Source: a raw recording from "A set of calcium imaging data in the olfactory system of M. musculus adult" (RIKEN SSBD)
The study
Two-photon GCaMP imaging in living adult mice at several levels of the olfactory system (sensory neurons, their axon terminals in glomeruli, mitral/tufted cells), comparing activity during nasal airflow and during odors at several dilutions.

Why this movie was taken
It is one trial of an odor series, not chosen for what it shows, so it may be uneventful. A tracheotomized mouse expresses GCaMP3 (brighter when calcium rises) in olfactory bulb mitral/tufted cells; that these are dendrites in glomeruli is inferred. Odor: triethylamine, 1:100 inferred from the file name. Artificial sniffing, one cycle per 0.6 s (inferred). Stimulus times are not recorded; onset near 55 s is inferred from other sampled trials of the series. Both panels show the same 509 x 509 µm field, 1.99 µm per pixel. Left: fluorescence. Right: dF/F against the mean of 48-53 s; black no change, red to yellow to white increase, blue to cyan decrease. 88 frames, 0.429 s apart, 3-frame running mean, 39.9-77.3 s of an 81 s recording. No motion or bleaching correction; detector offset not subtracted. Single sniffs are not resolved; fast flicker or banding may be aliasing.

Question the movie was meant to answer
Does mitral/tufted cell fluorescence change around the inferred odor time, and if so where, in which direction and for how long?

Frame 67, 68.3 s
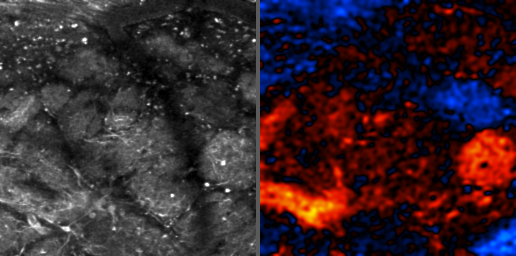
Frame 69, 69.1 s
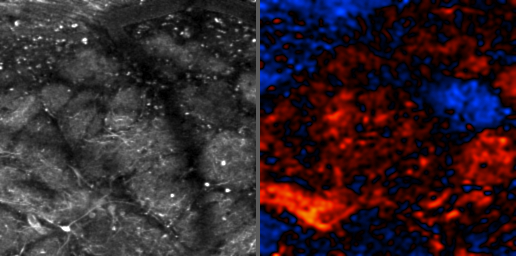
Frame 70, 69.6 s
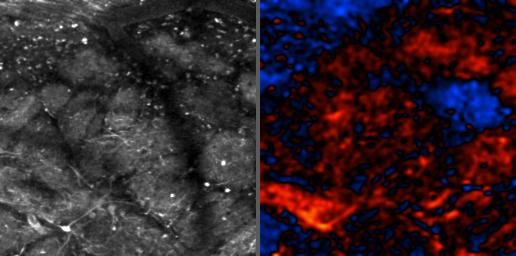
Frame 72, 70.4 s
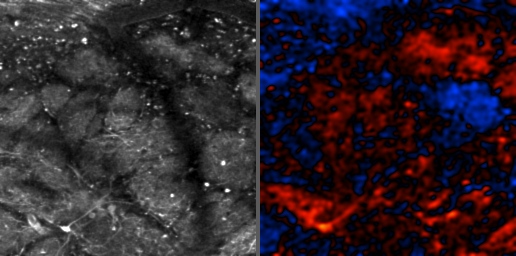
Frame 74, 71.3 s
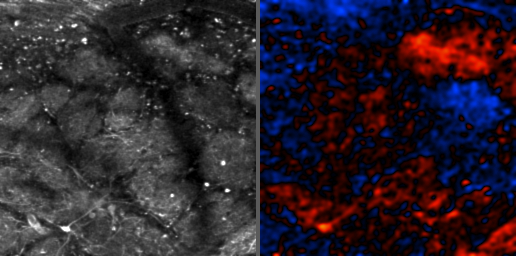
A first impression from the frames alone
One weakly excited glomerulus drops below its pre-odor level only when the response ends, and stays there for about nine seconds. Seen: this glomerulus is weakly raised during the response, reaches about 14-15% below reference at 68.3 s within a glomerulus-shaped outline, half recovers by 73.9 s and is slightly deeper again by 77.3 s. The notes say both repeat trials show it. The order limits the explanation: the drop coincides with the large neighbour's late rise, while the elongated neighbour is at its lowest (68.3-68.7 s). The elongated glomerulus's later plateau therefore cannot have started it, and the decrease also outlasts the large glomerulus's rise. Established elsewhere: suppressed mitral/tufted calcium usually came with suppressed glutamate input (PMC8059884). Inference: this may be a post-odor loss of tonic airflow-driven input, for example after-hyperpolarized or desensitized receptor neurons, or slow periglomerular or short-axon inhibition started by the neighbour. An after-suppression without odor-period suppression is not explained by the background.

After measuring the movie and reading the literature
Glomerulus dips below baseline after odor ends
When a 12-second odor response ended, one patch of output-neuron dendrites in a mouse olfactory bulb went from brighter than before the odor to dimmer than before within about a second and partly recovered over several seconds in all three trials, though slow drift of the image makes the true depth uncertain and a corner of the field did something similar.

Two limits come first. There is no blank trial, stimulus trace or input recording, so the cause is untested. And static puncta near the glomerulus end up about as dim as it does (-22, -12, -14% against -25, -17, -12%), so its depth below true baseline is uncertain.

What is seen: while triethylamine (inferred 55 to about 67.5 s) lights up most of the field, the glomerulus between the surface vessel and the vessel shadow is moderately excited (+18, +28, +37% over 61-67 s in three trials), and its fine dendrites brighten. When the response ends it falls 27-50 points, changing sign within about a second, to troughs of -26, -18 and -13% in the gray panel, or about -18, -12 and -9% in the display's dF/F. The dark patch has a glomerulus outline in 3 of 3 trials, and pre-odor windows show nothing like it. Puncta move only 1-5 points across that step and do not recover, while the glomerulus rises by 6-10 points later. So the step and partial recovery are not focus drift, though drift probably explains the deeper dip and renewed deepening in main. 'About nine seconds' is best read as several seconds, not fully recovered in main at 77.3 s.

It is not alone: 2 of 17 regions are below -6% in every trial, the other being the lower-left corner. The lower-right glomerulus dips for a second or two and rebounds.

The reader's ordering argument holds in part. The elongated glomerulus is near its lowest when the dip appears in main, so its later plateau cannot start it. The round neighbour's late rise coincides roughly, but in trial 6 the fall begins while that neighbour is flat, and the dip outlasts the rise. That is weak evidence for lateral inhibition.

The best explanation is a transient loss of airflow-driven resting activity after long excitation, through adapted sensory neurons or after-suppressed output cells. This is inference, at about 45%. Against a simple adaptation account, excitation does not predict the post-odor level across the 17 regions (Spearman 0.14, 0.02, -0.16), so something particular to the glomerulus is needed. Inhibition, a flow transient, hidden suppression and drift remain open.

Nearest work opened: mitral off-responses with long stimuli (PMC4219419) and MT suppression that mirrors reduced glutamate input (PMC8059884). I found no printed account of this dip, but the probable source paper and the odor-afterimage paper could not be read. Probably a new example of a known kind, from one field.

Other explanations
1. Lateral inhibition by still-active neighbours, about 20%. For: the round glomerulus and lower-left bundle rise late (67.4-68.7 s) as this one falls. Against: that rise is gone by 71-72 s while the dip persists; in trial 6 the fall starts while the round neighbour is still flat (33-35% at 67.0-67.4 s); the fall is shared with distant glomeruli; PMC8059884 reports MT suppression nearly always with less glutamate input. No perturbation test is possible.
2. Odor- or airflow-delivery change at odor-off, about 13%. For: a valve or flow transient could give late rises in some glomeruli and dips in others. Against: the dip lasts seconds. Needs a stimulus trace.
3. Suppression during odor, partly hidden by out-of-focus light, about 10%. For: the vessel shadow brightens about 200% at onset. Against: texture inside the glomerulus rises during odor and falls after. A mixture of excited and suppressed cells stays possible.
4. Ordinary return to baseline plus focus or brightness drift, about 12%. For: nearby puncta end up as dim as the glomerulus, and the gap below it is slightly negative. Against: it recovers while puncta do not, and 14-15 of 17 neuropil regions are at or above baseline at the same moment. Drift probably explains the greater depth and renewed deepening in main.

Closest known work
Nearest opened: PMC4219419 (passages): two-photon calcium with long odor stimuli; mitral cells occasionally show off-responses, none in almost 1000 tufted-cell pairs. Same: change at odor-off. Differs: somata; no below-baseline dip described in the passages read.
PMC8059884 (passages): glutamate and calcium in the same mouse glomeruli; suppression of MT calcium nearly always with suppressed glutamate. Same: glomerular MT suppression. Differs: suppression scored only to 0.5 s after offset.
PMC6597857 (passages): artificial inhalation, 20-s odors; phasic MTC suppression rare and seen only over high ongoing activity. Differs: not post-odor.
PMC3610170 (passages): GCaMP2 glomeruli; offset responses tied to sniff bursts in awake mice. Differs: sniffing not fixed; no lasting undershoot in the passages.
PMC5719977 (passages): mitral adaptation to continuous odor; no offset undershoot in the passages.
PMC4585128 (abstract opening only): 30-s odor habituates later glomerular responses, attributed by its title to reduced input.
PMC3761593 (Patterson et al. 2013, odor afterimage; cited): not in the open collection, not read; from its title the closest lead.
Left as new: at most, a repeatable dip confined to one glomerulus and a corner, unrelated to response size, in one field.

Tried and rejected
Lateral motion: below 0.5 px, unchanged by registration. Focus or brightness drift: present and slow; does not make the step or recovery, but is as large as the dip when measured on puncta, so depth is left open. Pure out-of-focus masking: unlikely, since texture rises with odor; texture is itself focus-sensitive. Duplicate frames: none. Chance: pre-odor test finds nothing. High reference window: earlier windows agree. Unique to one glomerulus: rejected. Depth follows excitation across regions: rejected.
Processing: the 3-frame running mean blurs timing by about 0.4 s but cannot produce a seconds-long value below both neighbours in time; the detector offset scales the percentages but cannot change the sign; fixed contrast and 8-bit gamma affect the gray depth, and the separately computed dF/F panel agrees in sign and shape. The excerpt ends at 77.3 s, so full recovery is not seen. Unaveraged raw frames were not available.

